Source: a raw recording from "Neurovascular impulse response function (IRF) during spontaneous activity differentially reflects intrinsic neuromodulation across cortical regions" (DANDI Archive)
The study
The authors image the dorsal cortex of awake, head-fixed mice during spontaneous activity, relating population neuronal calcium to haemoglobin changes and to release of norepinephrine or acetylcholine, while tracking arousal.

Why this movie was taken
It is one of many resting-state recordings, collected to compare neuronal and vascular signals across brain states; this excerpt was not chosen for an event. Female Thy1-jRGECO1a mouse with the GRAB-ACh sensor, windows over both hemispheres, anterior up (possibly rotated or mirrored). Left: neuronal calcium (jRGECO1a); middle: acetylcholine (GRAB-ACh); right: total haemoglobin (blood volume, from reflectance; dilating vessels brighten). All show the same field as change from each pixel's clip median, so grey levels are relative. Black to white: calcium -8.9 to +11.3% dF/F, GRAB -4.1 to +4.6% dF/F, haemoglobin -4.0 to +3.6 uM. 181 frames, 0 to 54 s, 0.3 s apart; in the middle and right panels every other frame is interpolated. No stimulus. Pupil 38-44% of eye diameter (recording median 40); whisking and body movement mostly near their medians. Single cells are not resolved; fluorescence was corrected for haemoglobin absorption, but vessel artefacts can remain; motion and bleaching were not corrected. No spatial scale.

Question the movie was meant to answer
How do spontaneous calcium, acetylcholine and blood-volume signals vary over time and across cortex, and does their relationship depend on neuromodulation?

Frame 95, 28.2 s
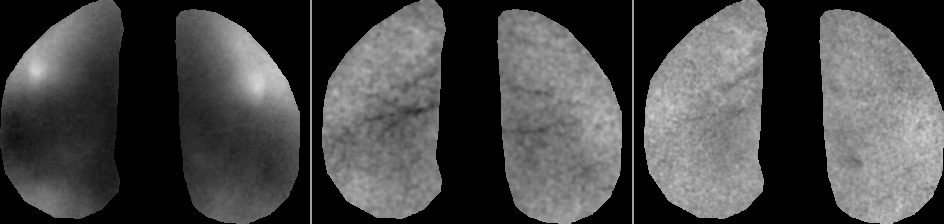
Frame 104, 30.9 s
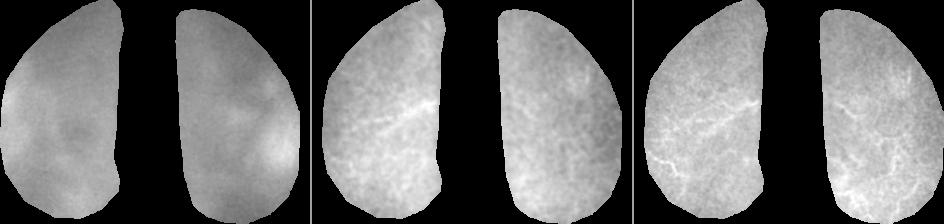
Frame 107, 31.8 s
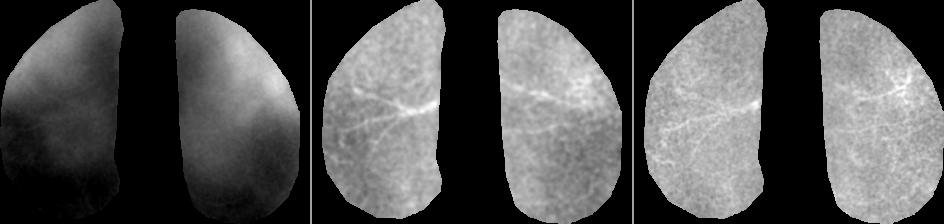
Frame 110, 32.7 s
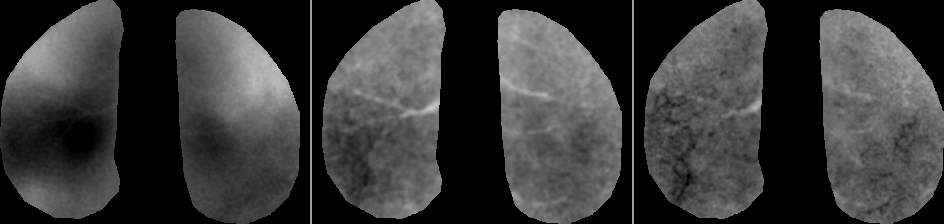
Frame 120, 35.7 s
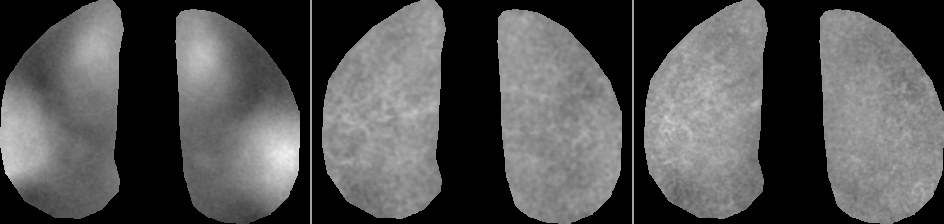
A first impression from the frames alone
Brief bilateral acetylcholine surge as pyramidal neurons fall silent. Notes record GRAB-ACh at about 4 to 4.5% above median at 31.2 s, roughly double what blood volume predicts. Central blood volume was steady and calcium was below median almost everywhere. The sheets show the flanks: broad calcium activity at 30.9 s, then deep posterior silence with GRAB-ACh still raised at 31.8 s. Leaked jRGECO1a light should fall when calcium falls, so crosstalk has the wrong sign. In other work, arousal-linked basal forebrain release can recruit inhibitory interneurons. It is a guess that release helped end the 30.9 s activity and deepen the 31.8 s silence. The clip's largest, still small, body movement falls in the same 2 s bin. The peak rests on one measured sample, and motion was not corrected.

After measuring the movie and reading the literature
A brief acetylcholine-sensor surge as cortical activity drops
In one resting mouse an acetylcholine sensor brightened across both sides of the cortex for about a second as nerve-cell activity dropped, but this is one event resting on one peak sample, about half of it goes with blood volume, and surges in other recordings mostly came with high activity.

The tests the causal idea needs either could not be run (mutant sensor, raw fluorescence, separate oxy- and deoxyhaemoglobin, full 10 Hz sampling, manipulation) or came out against it. What stands is one event in one movie.

At 31.2 s the acetylcholine sensor peaks over both hemispheres at +3.48%, the clip maximum, strongest in posterior-medial cortex. The frame is measured, but it alone defines the peak. Blood volume predicts about half; 1.5% remains after local HbT regression and 1.8% with the event left out of the fit, the largest residual in both cases. It is smooth and shows no vessel-edge sign of lateral motion. Against its being exceptional, it is the chosen extreme of the clip, and an equal GRAB jump at 52.8 s accompanies a blood-volume jump.

'As pyramidal neurons fall silent' is only partly right. Calcium fell from +3.4 to -3.2% between 30.9 and 31.2 s, and the six samples from the peak are the clip's lowest window, though three others are close. Posterior cortex was quietest only at 31.8 s, with antero-lateral cortex then active. Blood volume was not steady; it peaked at the same sample.

In the four other GRAB-ACh movies calcium was low at 0 of 11 prominent raw peaks and 3 of 25 residual peaks. In the main clip it was low at 5 of 11 residual peaks, so the mismatch recurs in this recording, which may reflect its state or imperfect correction. The residual predicts higher later calcium in 5 of 5 other movies; only the main clip shows a weak negative relation (r -0.22, shift fraction 0.04, uncorrected).

The likeliest account is an ordinary acetylcholine transient on a blood-linked baseline, with the fall in calcium coincidental or part of the same fluctuation. The residual map's resemblance to earlier calcium is no better than 7-9% of distant frames, so no link to preceding activity is claimed. Haemoglobin-correction residue is the main rival: GRAB follows HbT with r 0.88 and shows vessels with the same polarity. Leaked jRGECO1a light has the wrong sign. Sparse sampling could exaggerate the mismatch.

The nearest paper opened, PMC11177117, uses the same sensors and reports high calcium-ACh correlation. PMC3540901 shows that cholinergic input can both excite and suppress excitatory cells. What is left as new is one unexplained mismatch. The source paper itself could not be found.

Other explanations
1) Haemoglobin-correction residue, about 30% as main cause. For: GRAB follows HbT with positive sign (r 0.88); vessels appear in GRAB with the same polarity (vessel component r 0.90); HbT peaks at the same sample; an equal GRAB jump at 52.8 s accompanies an HbT jump. Against: HbT of 2.08 (48.0 s) and 2.28 uM (53.4 s) gives GRAB of only 1.58 and 2.36%, against 3.50% at 1.91 uM; the residual map does not follow HbT (r 0.02). HbR could not be checked.
2) Movement or illumination step, about 10%. For: the largest body-movement bin (2.7 against recording median 2.4 mV) is 30-32 s; the residual is positive almost everywhere (mean 1.49, spatial sd 0.59). Against: no vessel or vessel-shift signature, though no known shift served as positive control; the map varies from 0.5 to 2.4%. Axial motion is untested.
3) jRGECO1a light in the green channel, under 2%. 3-9% leakage is known (PMC11177117), but calcium was low, so the sign is wrong.
4) Acetylcholine suppresses pyramidal activity, about 8%. For: the clip's lowest calcium window starts at the peak; main-clip residual against calcium 0.3-1.8 s later r -0.22 (circular-shift fraction 0.04, one-sided, uncorrected). Against: that r is positive in 5 of 5 other movies (0.20 to 0.68), same mouse included; of the four deepest low-calcium windows, only 1 starts at high GRAB, the other 3 start with GRAB at -0.6 to -1.1%, although two of those contain smaller residual peaks (frames 13 and 121).

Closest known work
PMC11177117 (nearest; opened by passages): widefield jRGECO1a, GRAB-ACh3.0 and HbO/HbR in awake mice. Same: the sensors, wavelengths, haemoglobin correction; reports high spontaneous calcium-ACh correlation and 3-9% leakage. Differs: no event with ACh up and calcium down in the passages read. Left as new: one such mismatch, unexplained.
PMC3540901 (opened by passages): basal forebrain stimulation excites excitatory cells through muscarinic receptors and suppresses them through nicotinic receptors when cortex is desynchronised. Same: the proposed mechanism. Differs: electrical stimulation, single V1 cells.
PMC13251989 (opened by passages): cortical GRAB-ACh follows spontaneous pupil and face movement at 0.1-1 Hz. Same: brief spontaneous ACh changes. Differs: photometry, no pyramidal calcium in the passages read.
PMC10238096, PMC5105162 (not opened; abstract openings): cholinergic axons follow arousal. Differs: axonal calcium, no pyramidal comparison.
PMC12119086 (not opened; abstract opening): haemodynamic contamination of widefield fluorescence; bears on rival 1.

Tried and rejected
Interpolated frame: rejected, frame 105 is measured, though interpolation gives the event its triangular shape and only one sample defines the peak. Display clipping: lowers the peak. Median subtraction cannot create a transient. Taking GRAB every 6th and calcium every 3rd frame can exaggerate the mismatch, because calcium swings several per cent between samples; raw 10 Hz data were unavailable. Lateral motion: no sign, no positive control. High-pass test: noise-dominated, not used. Calcium kernels of 0.3-2.4 s: do not explain the residual. Residual map against earlier calcium: not distinctive, withdrawn as support. My earlier statement that low-calcium windows elsewhere lack a surge is narrowed: two contain smaller residual peaks. One search was refused as over the limit.

